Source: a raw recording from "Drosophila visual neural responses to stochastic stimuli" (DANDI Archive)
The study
The authors image neurons of the motion-detection circuit in the optic lobe of living fruit flies by two-photon microscopy during visual stimulation. They alter ion channel expression in single cell types to ask how the timing of excitatory and inhibitory inputs affects the speed tuning of the direction-selective T4 and T5 cells.

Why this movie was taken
It is one recording of many, from a female control fly (Tm3_ArcLD, no manipulation listed); other flies carry RNAi against slowpoke or cacophony in Tm3. Tm3 neurons, excitatory medulla inputs to T4, carry the voltage indicator ArcLight, which dims slightly on depolarisation. One grey panel shows fluorescence (930 nm excitation). The clip runs 0 to 59.69 s, 195 frames, each averaging 4 raw frames (about 0.31 s at the stated 13 Hz; the series header's 3 Hz is taken as an error). Frames appear already motion-corrected, which can leave black margins and jumps; 1 px smoothing, fixed contrast, gamma 0.8, 2x enlargement; bleaching uncorrected. Scale and the stimulus shown are not recorded; orientation may be rotated or mirrored. Voltage signals may be too small to see; horizontal stripes or uniform flicker are probably stray stimulus light. The clip was not chosen for its content and may be uneventful.

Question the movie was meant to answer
Does Tm3 ArcLight fluorescence change over time during a session with visual stimuli, and if so, where and how fast?

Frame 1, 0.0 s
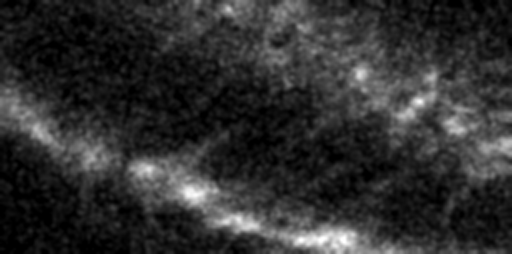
Tm3 neurons carry light-increment signals through the medulla in the fly's ON motion pathway, and here their ArcLight-labelled membranes form two layers of neuropil. The continuous, bright, curved band probably contains arbors stacked side by side from many retinotopic columns. The broader, patchier zone across the dark gap is probably a second arbor layer, and the faint strands leaving the band are probably axons. From known anatomy, the band could be the M9-M10 layer, where Tm3 contacts T4 dendrites, but without recorded orientation I can't assign it.

In other work, L1 hyperpolarises to brightening and releases less glutamate, relieving inhibition of Tm3. Tm3 then depolarises briefly and excites T4 with acetylcholine; T4 computes direction by comparing this input with differently timed ones. Slowpoke (a calcium-activated potassium channel) and cacophony (a voltage-gated calcium channel) could shape that timing. This control fly supplies the unmanipulated reference.

ArcLight's voltage sensor dims its fluorescent protein on depolarisation, so active arbors should darken slightly. For now this frame gives only a starting level: bright patches show where labelled membrane is dense or strongly expressing, not which cells are hyperpolarised. With 0.31 s averaging, fast transients would be blunted.

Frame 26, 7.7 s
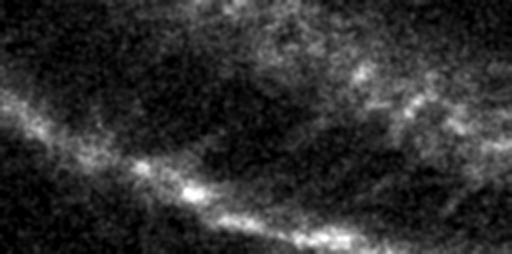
Tm3 neurons give their first likely voltage response at 6.8 s. Both arbor layers dim together, the patchier layer by about 8% and the band by about 4% against the preceding seconds. They stay low to 7.4 s and are back near their earlier level by 7.7 s. ArcLight dims on depolarisation, so this fits a brief excitation shared by many Tm3 cells, as a widespread brightening would produce. In other work Tm3 responds transiently to full-field light-on steps (PMC6845231). The arbors keep their places and outlines on average, so a depth shift is less likely, but one event cannot yet be tied to a stimulus.

Individual varicosities in the patchier layer brighten, fade and change outline from moment to moment without a consistent direction. That is mostly photon noise on small structures; only the sum over a layer steadies enough to show a change of a few per cent.

The faint strands in the gap come and go but recur at similar places and slants, which supports their being axons linking the layers.

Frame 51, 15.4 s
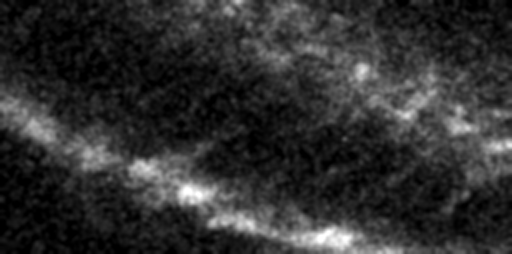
Tm3 membranes return from the brief dimming in two stages. The patchier layer stays about 3% below its earlier level until about 11.4 s, then rises by about 4%, roughly 5 s after the dimming began; the band rises by only about 2%, close to its noise. A depolarisation with a quick peak, a small sustained part and an end at light-off would look like this, though the stimulus is unknown and one cycle is thin evidence.

The oblique neurite in the patchier layer looks like separate beads at 10.2 s, a V at 11.7 s and a straight line at 12.9 s. Depolarisation would not redraw a neurite, and growth would not reverse so fast; photon noise on a thin process is the simplest cause, with slight brain movement adding to it.

At 14.2 s a straight process leaves the band into the gap more clearly than before, further support for axons joining the two layers.

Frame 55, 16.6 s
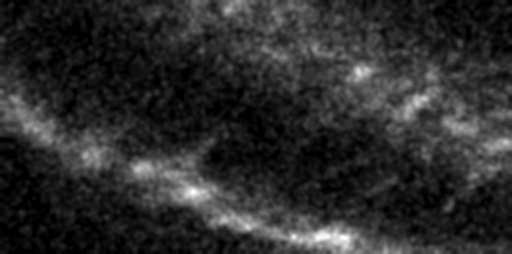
Tm3 neurons dim again at 16.6 s, and this is probably a second voltage response. Within one 0.3 s frame the band falls by about 11% and the patchier layer by about 9%, after holding steady to 16.3 s. The first shared dimming began at 6.8 s, so two similar events now lie about 10 s apart, as a repeating stimulus would give. Such a repeat by chance movement of the brain is harder to explain.

ArcLight's dimming in both layers at once means the depolarisation reaches both sets of arbors of these cells within the frame time, as expected for graded potentials spreading through a small neuron or for a visual input shared by neighbouring cells.

The brightest band patch looks like a smaller core in this frame, and the V-shaped neurite of the patchier layer straightens and bends between frames. Lower signal and photon noise are enough to explain those outlines; the overall arrangement of the arbors does not shift.

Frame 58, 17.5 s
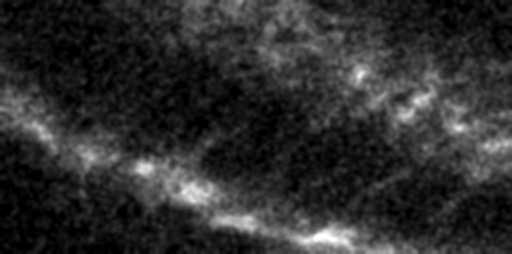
Tm3 membranes recover over about a second, so the response is transient. Both layers are still 6-7% below their earlier level at 16.9 and 17.2 s and about 3% below at 17.5 s. In other work ArcLight follows voltage within about 10-80 ms (PMC6823504), so this slower decay probably belongs to the neurons or their inputs, for example adaptation upstream or inhibition and potassium currents in Tm3. The movie cannot say which.

The brightest band patches look sharper again by 17.5 s, as expected when more signal returns; it does not require the optical section to have moved.

In the patchier layer, the oblique neurite shows two bead-like spots at 16.9 and 17.2 s and is nearly joined at 17.5 s, while a neighbouring varicosity goes from elongated to compact. These small differences between neighbours are within noise and sit on top of the shared recovery.

Across the gap, one faint strand reads as a longer oblique line by 17.5 s, probably an axon standing out better from noise, not growing.

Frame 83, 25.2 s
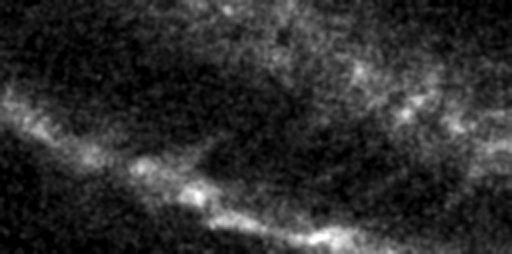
Tm3 arbors repeat the slow part of the earlier response. After the transient, the layers stay about 1-3% below their level before 16.6 s until about 21.5 s. They then rise by about 3% in the band and 4% in the patchier layer, again roughly 5 s after the dimming began. Two cycles with the same order, a sharp dimming, a weak plateau and a brightening, suggest a light-on step followed by a light-off step, but the stimulus was not recorded. Beneath this, resting brightness has slipped by a few per cent since the start, most simply mild bleaching.

From 18.8 to 20.0 s a thin process runs from the patchier layer into the gap, while a short branch rises from the band at a similar slant and remains visible to 25.2 s. Processes leaving both layers strengthen the case for axons joining them, and their shared slant fits the parallel organisation known for the medulla.

The oblique neurite is nearly continuous at 24.0 s and two beads at 25.2 s, a difference small enough for noise.

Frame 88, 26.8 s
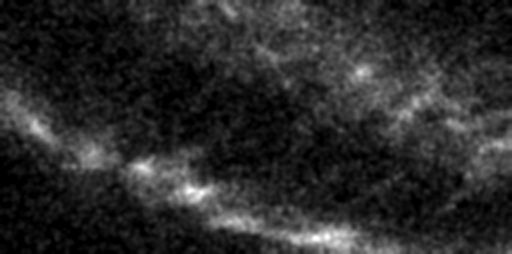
Tm3 neurons respond a third time: both layers begin to dim at 26.5 s and by 26.8 s the band is about 10% and the patchier layer about 12% below the preceding seconds. The three onsets, near 6.6, 16.6 and 26.5 s, are about 10 s apart, and each involves both layers together. That regularity makes a stimulus-driven depolarisation much likelier than chance shifts in depth, which should neither keep time nor dim both layers alike. An instrument fluctuation with the same period is not excluded by brightness alone.

In the patchier layer, the broad varicosity beside the oblique neurite becomes a thinner, dimmer streak at 26.8 s and the neurite's beads spread into a fainter line. Each is much noisier than its layer, so their shared dimming fits the response, while their changed outlines are probably noise at lower signal.

The band's short branch fades after 25.8 s. It is faint enough to be lost in single frames without having moved or retracted.

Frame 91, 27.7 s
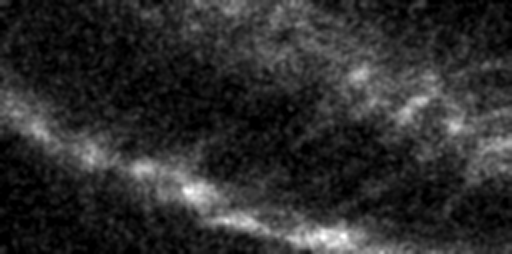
Tm3 neurons recover from the third dimming, again over about a second. The band is still 7-9% and the patchier layer 8-9% below their earlier level at 27.1 and 27.4 s; both are about 3% below at 27.7 s. The same decay after each event supports a transient depolarisation. In other work Tm3 responds transiently to light-on steps (PMC6845231).

In the patchier layer, the varicosity that had thinned to a streak is broad and diffuse at 27.1 s and a compact bright spot by 27.7 s. Its return in brightness follows the layer as a whole, while its changes in outline are probably noise. The oblique neurite beside it separates into two beads and nearly rejoins in the same second.

The short branch from the band is visible again at 27.1 s as a thin line into the gap, and is lost by 27.7 s. Its return shows it had not retracted. The slanting process seen along the patchier layer's inner edge at 26.8 s is gone by 27.1 s, so it is not good evidence of a sideways neurite.

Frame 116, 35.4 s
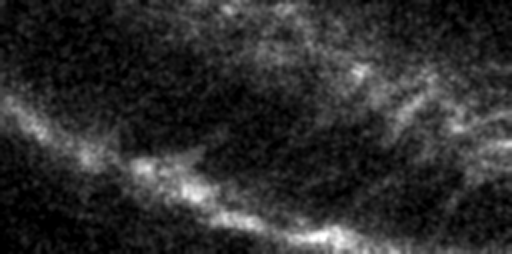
Tm3 arbors go through a third slow phase. Both layers stay about 3-5% below their level before 26.5 s until about 31.5 s, then brighten by about 2% in the band and 3% in the patchier layer, again near 5 s after the dimming began. The repeated brightening fits the end of a weak sustained depolarisation, as at light-off. It does not restore the starting level: by about 35 s the band has lost roughly 7% and the patchier layer roughly 9% since the first seconds. That slow loss, with the arrangement unchanged, is most simply bleaching.

In the patchier layer, the oblique neurite is two beads at 30.2 s, gains a curved upper end at 31.4 s, and looks like a longer, more even line at 35.4 s. Photon noise can fill or empty the thin stretch between beads in single frames, so no change in the neurite itself is implied.

The band's short branch and a process from the other layer recur at the same places, as stable axons near the noise limit would, though none can be traced all the way across in one frame.

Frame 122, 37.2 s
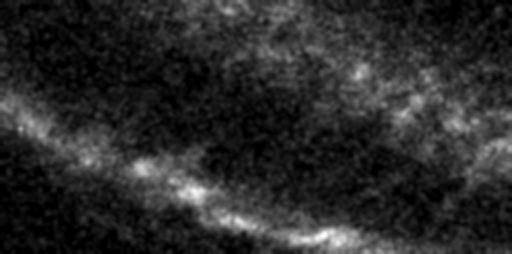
Tm3 neurons respond a fourth time, on schedule but more weakly. Both layers slide from about 3-4% below the preceding seconds at 36.6 s to about 5% in the band and 8% in the patchier layer at 37.2 s. The onset is again close to 10 s after the last, which supports a repeating stimulus. Its smaller, more gradual start may reflect variable responses or simply noise, which is 2-3% per frame for a whole layer.

The oblique neurite in the patchier layer shows a bright lower end with a curved upper part at 35.7 s, blurs at 36.0 s, is a straight line by 36.3 s, and ends as two beads. Because two beads keep recurring at the same places along it, they are probably real varicosities, possibly synaptic swellings, joined by a thinner stretch that noise easily hides.

A slanting process leaving the patchier layer stays at one place through most frames and is faint by 37.2 s, as the band's short branch also weakens. Both fit stable axons whose faint signal is easily lost in one frame.

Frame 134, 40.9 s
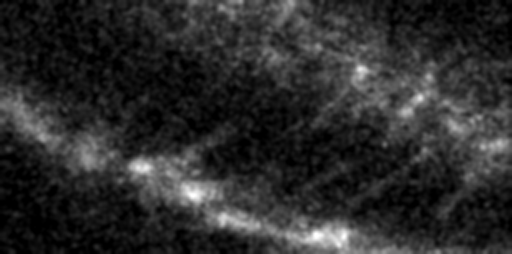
Tm3 neurons recover unevenly from the fourth response. The layers are 4-5% low at 37.5 s, nearer their earlier level at 37.8 s, low again at 38.2 s, and then settle within about 1-3% of it. The shape is noisier than after the third dimming, but the direction is the same.

Tm3 axons show their parallel arrangement clearly at 40.9 s, with several thin processes crossing parts of the gap together. One leads away from the compact varicosity in the patchier layer, and another runs from that layer's inner edge to just short of the band. Their shared slant fits axons of neighbouring cells, each probably linking a cell's two arbors. The tissue of the patchier layer jumps slightly sideways at 40.0-40.3 s and mostly returns by 40.6 s, so small movement may have helped, but most of these processes are no stronger here than in several earlier frames.

The oblique neurite's two beads are distinct at 39.1 and 40.9 s, supporting real varicosities.

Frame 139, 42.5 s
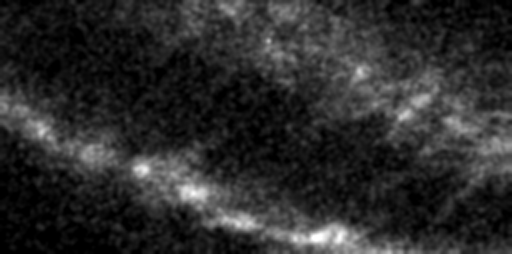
Tm3 arbors brighten slightly in the later part of this interval, from about 41.5 s, roughly 5 s after the fourth dimming began and at the point in the cycle where they brightened before. It fits the end of a weak sustained depolarisation, but the rise is only a few per cent, and these few frames cannot establish it alone.

The parallel axons seen at 40.9 s are much harder to see by 41.2 s, while both arbor layers stay in place. Loss within one 0.31 s frame is too fast for retraction, and a few per cent change in ArcLight would hardly erase them; photon noise on thin, faint processes is enough. The band's short branch and the process farthest along the patchier layer are visible again by 41.5-41.8 s, and by 42.5 s the latter curves continuously into that layer, good evidence that it joins the arbors there.

The oblique neurite's two beads persist through most of these frames, clearest at 42.2 s, strengthening the case for real varicosities.

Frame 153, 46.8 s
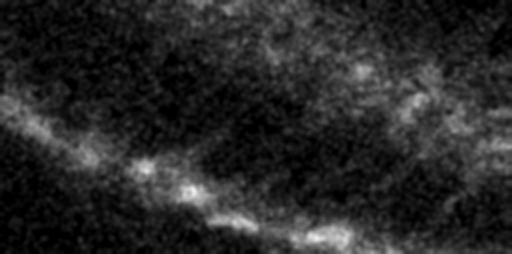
Tm3 neurons give their strongest response at 46.8 s, when the band falls to about 11% and the patchier layer to about 14% below the preceding seconds. It follows the fourth event by about 10 s, so five dimmings now keep the same rhythm, and a stimulus-driven depolarisation is the best explanation. The response is not confined to one arbor layer: the band dims too, most clearly in its large far patch, while smaller patches vary too much in one frame to judge separately.

The compact varicosity, oblique neurite and its neighbour dim with the rest of their layer and look more diffuse. Fewer photons make outlines poorer, so this does not require a depth or tilt change.

Tm3 axons keep their places. The band's short branch reaches into the gap from 43.1 to 46.2 s, the process farthest along the patchier layer recurs, and between them a parallel segment returns at 43.1, 44.6 and 46.2 s, roughly where one process nearly crossed at 40.9 s. A real axon there no longer rests on one frame.

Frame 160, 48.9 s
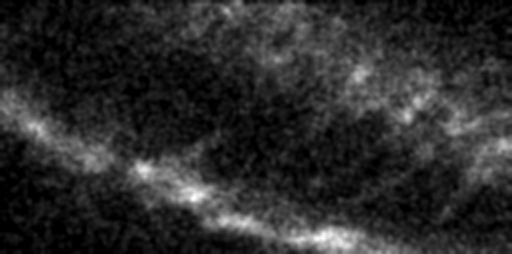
Tm3 neurons recover from the strongest dimming over one to two seconds, more slowly than they fell. The band is still 10% and the patchier layer about 10% below their earlier level at 47.1 s; both remain 6-9% low to 47.7 s and 3-5% low at 48.0 s, and they are near it by 48.9 s. The fast fall and gradual return repeat the form of the earlier responses and fit depolarisation followed by adaptation or inhibition, though the movie does not show the cause of the decay.

Single structures give only noisy versions of this. The oblique neurite is a longer line with a bright lower end at 47.1 s, nearly continuous at 48.0 s and two beads at 48.3 and 48.9 s, while its neighbour goes from compact at 48.6 s to a broader curve.

Axons recur in their established places: the process farthest along the patchier layer is a straight line at 48.0 s, and the parallel segment between it and the band's branch returns at 47.1 and 48.0 s, then faintly at 48.9 s.

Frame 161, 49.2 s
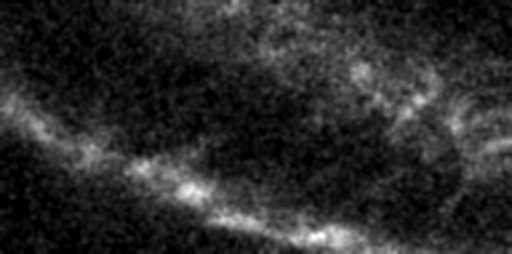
Tm3 arbors show no new response in this 0.3 s step. The band holds its level and the patchier layer's small dip is within the usual 2-3% scatter, as expected some 2.5 s after the last dimming began, once the fast part has passed.

The oblique neurite keeps its two beads at nearly the same spacing while the brighter one switches from the lower to the upper. That constancy adds support for real varicosities, and the swap is within the usual flicker. Its curved upper end is visible, its neighbour gathers from a broad curve into a compact spot, and a patch farther along becomes a streak. Depolarisation would not redraw three structures differently, and photon noise on small structures accounts for such one-frame changes.

The axon farthest along the layer curves into the arbors again, as at 42.5 s, supporting that junction, while the band's short branch and the parallel segment are weaker in this frame.

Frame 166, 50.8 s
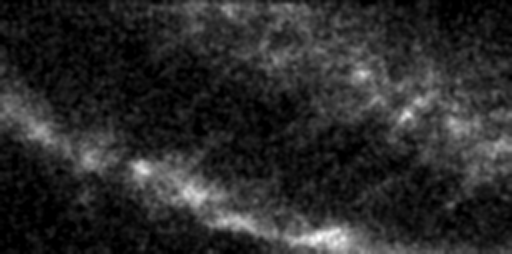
Tm3 arbors stay in the weak, late phase of the fifth response: to 50.8 s both layers remain about 4-5% below their level before 46.5 s, with no further transient. A small sustained depolarisation would hold ArcLight down in this way; the slow loss of signal over the recording adds to the difference.

One dense patch of the band softens by 50.8 s while the patch beside it stays compact and bright. A retinotopic stimulus could depolarise one cell without its neighbour, but a single patch varies by about 5% from frame to frame, so one frame is no evidence of a local response.

In the patchier layer, the oblique neurite is two beads at 49.5 s, nearly continuous at 49.8 s, and two beads again at 50.8 s with the lower now brighter. The beads return at nearly the same places, as fixed varicosities would, and the neurite's upper end turns away from the gap in most frames, so that bend is probably a real continuation or branch.

The band's short branch reaches into the gap at 49.5 s, then weakens.

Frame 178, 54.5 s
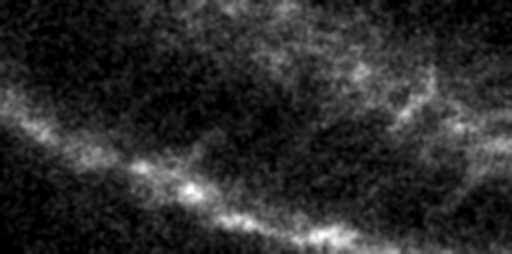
Tm3 arbors leave the plateau of the fifth response: from about 51.5 s the band brightens by about 3% and the patchier layer by about 4%, again some 5 s after the dimming began. The same step has followed each of the last four responses, which makes a light-off step, ending a weak depolarisation, a reasonable inference although the stimulus is not recorded.

The band patch that had softened at 50.8 s is compact and bright by 52.0 s, softens at 52.6 s and is compact again from 53.2 s. These quick reversals of one patch have no rhythm and are within its frame-to-frame noise.

The oblique neurite's upper end turns away from the gap at 53.8 s and is a distinct bend by 54.5 s, strengthening the case for a real continuation or branch.

The band's short branch is a thin line at 52.0 s and stays faintly visible. The axon farthest along the patchier layer is a thin straight line at 52.6 s and curves into the arbors by 54.5 s. At 53.8 s parallel segments reappear between them, consistent with neighbouring axons.

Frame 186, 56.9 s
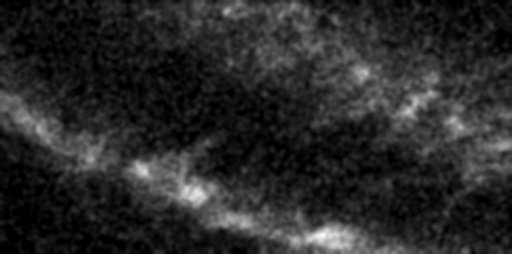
Tm3 neurons respond a sixth time. The band falls about 7% at 56.6 s and both layers are about 9% down at 56.9 s, once more 10 s after the previous onset. Six dimmings on one rhythm are strong evidence that the population is being driven together, most likely by a repeating full-field change in light.

The band patch just beyond the brightest one weakens most visibly, while the large patch farther along stays bright. One patch in two frames is too noisy to show a local response: averaged over all six events, the patches examined dim by roughly 4-9%, without a reliable difference between them.

The band's short branch is visible throughout, faintest at 55.7 s, and at 56.9 s a thin process seems to join its base to the brightest patch, which would need to recur to be trusted.

In the patchier layer, the oblique neurite arches toward its neighbour at 55.7 s, then is a separate oblique line again, so a connection between them is unsupported. The axon farthest along that layer fades, then curves into it again at 56.9 s.

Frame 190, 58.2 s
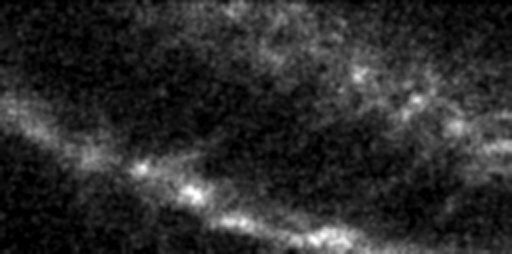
Tm3 neurons recover from the sixth response, somewhat unevenly: the layers are 4-6% low at 57.2 and 57.5 s, 7-8% low at 57.8 s, and back near their earlier level by 58.2 s. As after the earlier events, the fast fall is followed by a return over about a second.

The softening of the compact varicosity, oblique neurite and neighbour at 57.8 s therefore belongs to a dimming of both layers, not only to these structures. It could be the tail of the response or noise added to it. The band patches sharpen at 58.2 s as signal returns; the dimmer stretch toward the band's far end in that frame is within its usual scatter.

The neurite's two beads keep nearly the same spacing from 57.2 s, again favouring fixed varicosities.

The process that seemed to join the band's short branch to the brightest patch does not recur clearly; at 58.2 s the branch leads instead toward the neighbouring compact patch, leaving its entry point unresolved.

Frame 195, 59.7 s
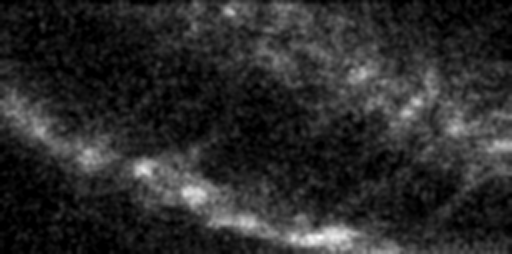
Tm3 arbors end the recording in the late phase of the sixth response, about 2-3% below their level just before it, with no new transient to 59.7 s. The band stretch that looked dim at 58.2 s regains form, and the compact varicosity softens until about 59.4 s and partly recovers, both within the noise of such small regions.

The oblique neurite becomes a continuous line at 58.8-59.1 s, then two beads at nearly the same spacing by 59.7 s, with its upper end again turning away from the gap. This supports fixed varicosities and a real continuation or branch.

The axon farthest along that layer becomes clearer from 58.8 s and ends as a long line curving into the arbors, a good view of that junction.

Over the minute, the cells dimmed together six times at 10 s intervals, each time sharply and then decaying, as repeated depolarisations to a stimulus would. Between responses, brightness also fell slowly, by about 9% in the band and 13% in the patchier layer, most simply through bleaching. Linking the responses to light needs the stimulus record.

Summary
Tm3 neurons relay brightness increments through the medulla to T4. In other work, light-on relieves glutamatergic and GABAergic inhibition, Tm3 responds transiently (PMC6845231), and it excites T4, probably with acetylcholine (PMC5435463). Here ArcLight-labelled membranes form a dense, curved band and a patchier layer, probably two arbor layers joined by axons.

Both layers dimmed together six times, starting near 6.6, 16.6, 26.5, 36.6, 46.6 and 56.6 s. Each time ArcLight fell within one or two frames (0.3-0.6 s), by 5-14% at its lowest, decayed back over about a second, and stayed about 1-5% low. It then rose 2-4% about 5 s after onset in the five cycles recorded that far. The arbors did not shift or lose sharpness as they dimmed. The best explanation is a population depolarisation driven by a repeating stimulus, probably light-on and light-off steps of 5 s each. Beneath it, brightness fell slowly, by about 9% in the band and 13% in the patchier layer, most simply by bleaching. Arbors and axons kept their places; most frame-to-frame changes in their outlines were photon noise.

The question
Yes: Tm3 fluorescence changes over time, in both layers together. Averaged over the first second of six events, it drops about 7% in the band and 8% in the patchier layer, with an interval of 10.0 s. The fall is as fast as the frames resolve; the fast part decays with a time constant of about 0.5-0.8 s. In other work ArcLight follows voltage in about 10-80 ms (PMC6823504), so that decay is probably neural. The drop scales the whole pattern, and no patch differs reliably, which suits a full-field stimulus. The nearly dark tissue-free background does not dim, which argues against stray light but cannot exclude a change in laser power. Clips from one other control fly and a slowpoke-RNAi fly lack this 10 s rhythm, while one from a cacophony-RNAi fly has a similar one, so it is not a constant instrument fault. The stimulus record is needed to confirm a visual cause and to measure true latency; individual cells need averages of raw frames.

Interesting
First, the response has a transient and a weak sustained part, ending with a step up about 5 s later. Confidence is high for the rhythm, fairly high for depolarisation, and moderate for light-on and light-off. Aligning raw frames to the stimulus, and comparing decay with slowpoke and cacophony RNAi, would test whether these channels shape it.

Second, thin parallel processes span much of the gap. They are faint in single frames (several at once at 40.9 s) but persist throughout, and averaging the whole movie shows them running from near the band toward the patchier layer. They are probably axons linking each cell's two arbors; a z-stack or single-cell labelling would settle whether each crosses fully.

Third, the oblique neurite carries two swellings whose positions stay fixed all minute; noise merges them in some frames. Confidence is high for two varicosities and low for synapses, which a presynaptic marker such as Bruchpilot would test. The band's dense patches also keep their order, but they need not be one column each: in electron microscopy, Tm3 cells span several columns and their processes in M10 do not match single columns (PMC5435463).

